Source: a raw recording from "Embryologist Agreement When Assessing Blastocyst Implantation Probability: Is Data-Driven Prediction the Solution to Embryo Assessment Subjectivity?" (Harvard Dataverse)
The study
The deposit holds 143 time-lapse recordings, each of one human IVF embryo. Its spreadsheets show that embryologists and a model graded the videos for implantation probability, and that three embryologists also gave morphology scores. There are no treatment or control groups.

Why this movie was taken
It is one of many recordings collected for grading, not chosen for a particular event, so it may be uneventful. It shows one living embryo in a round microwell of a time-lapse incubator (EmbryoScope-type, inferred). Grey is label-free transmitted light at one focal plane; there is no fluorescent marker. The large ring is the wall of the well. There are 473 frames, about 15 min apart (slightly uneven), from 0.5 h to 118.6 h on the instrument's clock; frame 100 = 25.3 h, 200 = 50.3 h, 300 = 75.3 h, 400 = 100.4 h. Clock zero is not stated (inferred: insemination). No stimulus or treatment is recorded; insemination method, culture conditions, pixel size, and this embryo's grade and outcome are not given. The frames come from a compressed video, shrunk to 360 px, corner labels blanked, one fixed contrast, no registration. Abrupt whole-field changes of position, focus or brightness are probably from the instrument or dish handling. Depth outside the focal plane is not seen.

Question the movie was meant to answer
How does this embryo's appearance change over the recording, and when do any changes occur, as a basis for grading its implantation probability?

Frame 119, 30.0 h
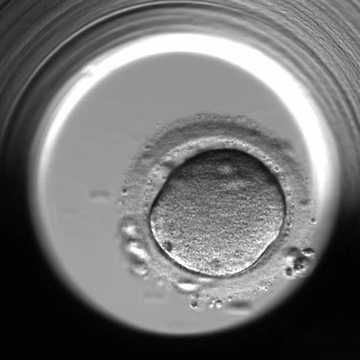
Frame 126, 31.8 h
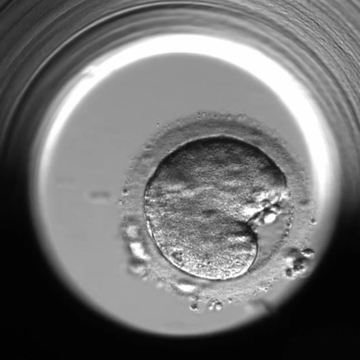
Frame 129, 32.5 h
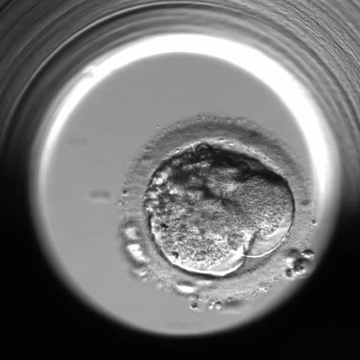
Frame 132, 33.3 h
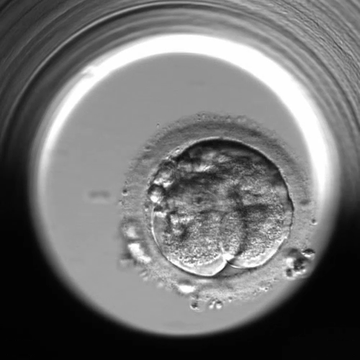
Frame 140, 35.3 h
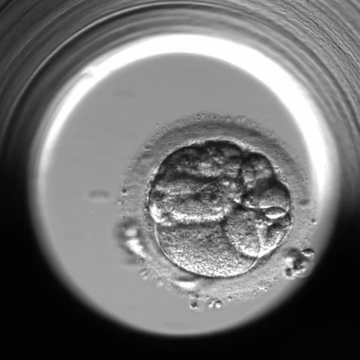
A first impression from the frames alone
The first cleft appears to travel around the cortex while a cytoplasmic inclusion stays put. Seen: the only deep notch lies on the debris-side flank at 31.8 h, lower on that flank at 32.5 h, and near the basal pole at 33.3 to 34.0 h. By eye the shift is about 50 degrees in 1.5 h. The dark inclusion under the opposite basal cortex is in nearly the same place at 31.8 and 32.5 h, so rolling of the whole cell does not easily explain the first part. Inference: the first ingression regressed and a second formed elsewhere, or the contractile zone moved as competing spindle midzones signalled to the cortex. Either would link the one-sided furrow to the multi-way division that the notes treat separately.

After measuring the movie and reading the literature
The moving first cleft may be cell rolling
When this human egg first divides, the visible groove slides about 60 degrees around the cell in an hour, but the marks said to stay still also move, so the egg's contents are probably rolling or shearing, although these images cannot prove it.

The decisive test, measuring how the cell's own cortex turned, could not be completed. Patch matching recovers an artificial 25 degree turn and reports none before cleavage, but in all five steps during the cleft's movement its spread includes zero, as it does for a mirrored frame. What follows rests on hand-tracked features in one embryo.

The first reader saw the deep notch move from one flank of the dividing zygote towards the lower pole while a dark inclusion stayed in place, and proposed that the furrow regressed and re-formed, or that the contractile zone moved.

The cleft does move: about 23 degrees at 31.8 h, 60 at 32.5 h, 85 at 32.8 h, then back; an automatic estimate of the fluid gap agrees where it works. Zona and firmly attached debris are still to 0.3 pixel.

The stationary inclusion does not hold up. Two marks are seen in five of the six frames 123 to 128. Between frames 125 and 128 both move clockwise, by 24 and 41 degrees, while the cleft moves 39. The mark in frame 129 near the old site is probably a different one. Several facts count against simple rolling: single steps agree poorly (25 against 4 degrees in one, 0.5 against 12 in another), the marks converge, one link is inferred, and at the two largest later steps their identities are ambiguous; if their order is kept, they lag behind the cleft.

A notch is visible in 11 of 11 frames from 124 to 134, so regression and re-formation is not seen, although blebs hide its base in three frames and sampling is every 15 minutes. The best account, at about 60%, is that lobes roll or shear inside the zona and carry part of the cleft. A new lobe overlapping the focal plane may explain much of the rest, or all of it (25%). Single-plane overlap and choice of stills could have produced the first reader's impression.

Among three other embryos, one shows a cleft shift over 30 degrees (OTPI_1203, about 56), one about 20 (KOHP_1370) and one about 15 (CDYK_1028), in which an inclusion moves about 38 degrees with little cleft movement. In none of the three was joint movement of marks and cleft shown.

The nearest opened paper scored 966 human embryos; 23.7% showed blastomere rolling followed by fragments around this time (PMC6521525). Primate zygotes show cortical flow rotating surface marks during the first furrow (PMC6814755). What remains here is one cleft-angle track. The dataset record does not mention it, and the source paper could not be read. Spindle, myosin and cause are untested.

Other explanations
1. New lobe overlapping the focal plane, with local cytoplasmic flow moving the marks (about 0.25). For: a rounded right lobe appears at f128 and fills the flank by f129-130, exactly when the cleft jumps most; CDYK_1028 shows inclusions can move independently of a cleft. Against: an actual in-plane notch persists and later drifts back. May well combine with rolling.
2. First ingression regressed, second formed (about 0.08). For: notch base hidden by blebs f125-127; 15-min steps. Against: no notch-free frame in 11, and no frame seen with two separate notches on this flank.
3. Contractile zone moved through the cortex (about 0.05). For: on one reading the cleft outruns the marks. Against: marks are not stationary; no label.
4. Cortical flow towards a furrow, as in primate zygotes: could account for marks converging and moving towards the opposite flank (180-200 deg); not separable here and compatible with the first two.
5. Stage or dish movement: excluded by a check.
Raw data: the movie is a single focal plane, not a projection, but overlap of out-of-focus lobes, 15-min sampling, downsizing and compression can create an apparent shift or a false mark identity. Choosing three stills produced the impression of a stationary inclusion.

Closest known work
Nearest: PMC6521525 (opened). 966 human embryos; after the first division 'twist-and-crumble' (blastomere rolling followed by fragment generation) in 229 (23.7%). Same: rolling with fragments around the first division. Differs: scored after t2, no cleft angles or internal marks, not specific to multi-way division. Left as new: only a cleft-angle track in one disordered division.
PMC6814755 (opened): rhesus/baboon zygotes; asymmetric furrows, and cortical membrane flow rotates polar bodies and beads into the furrow. Differs: the furrow itself is not described as migrating round the cortex in the passages read.
PMC5081708 (opened): human cleavage planes; sister pairs shift at the 4-cell stage.
PMC5575028, PMC11180787, PMC11199590, all opened: tripolar or multipolar human first divisions; no migrating furrow in the passages read.
PMC9016623 (opened): unilateral, branching furrows in multinucleate Dictyostelium; mechanism lead only.
PMC9528162 and PMC9356443: abstracts only.

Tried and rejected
Sector texture correlation gave +26.5 (NCC 0.57) and +17.5 (0.35) for f128-129 and f129-130 in one sector, agreeing with the cleft, but -12 and +1.5 in the neighbouring sector, and it includes cell edges: not used. Rigid texture rotation: +28 for f128-129 but -30 for f129-130 and -24 for f127-128, near null; a second landscape gave -24, +14, +10 for the same three steps. Mutual patch matching: positive controls passed, cleavage steps no better than the mirrored null. Automatic mark finder picked cell edges; fluid-gap centroid contaminated. Left-flank fragment locus moved about +20 deg f128-131 and then back, noisy.

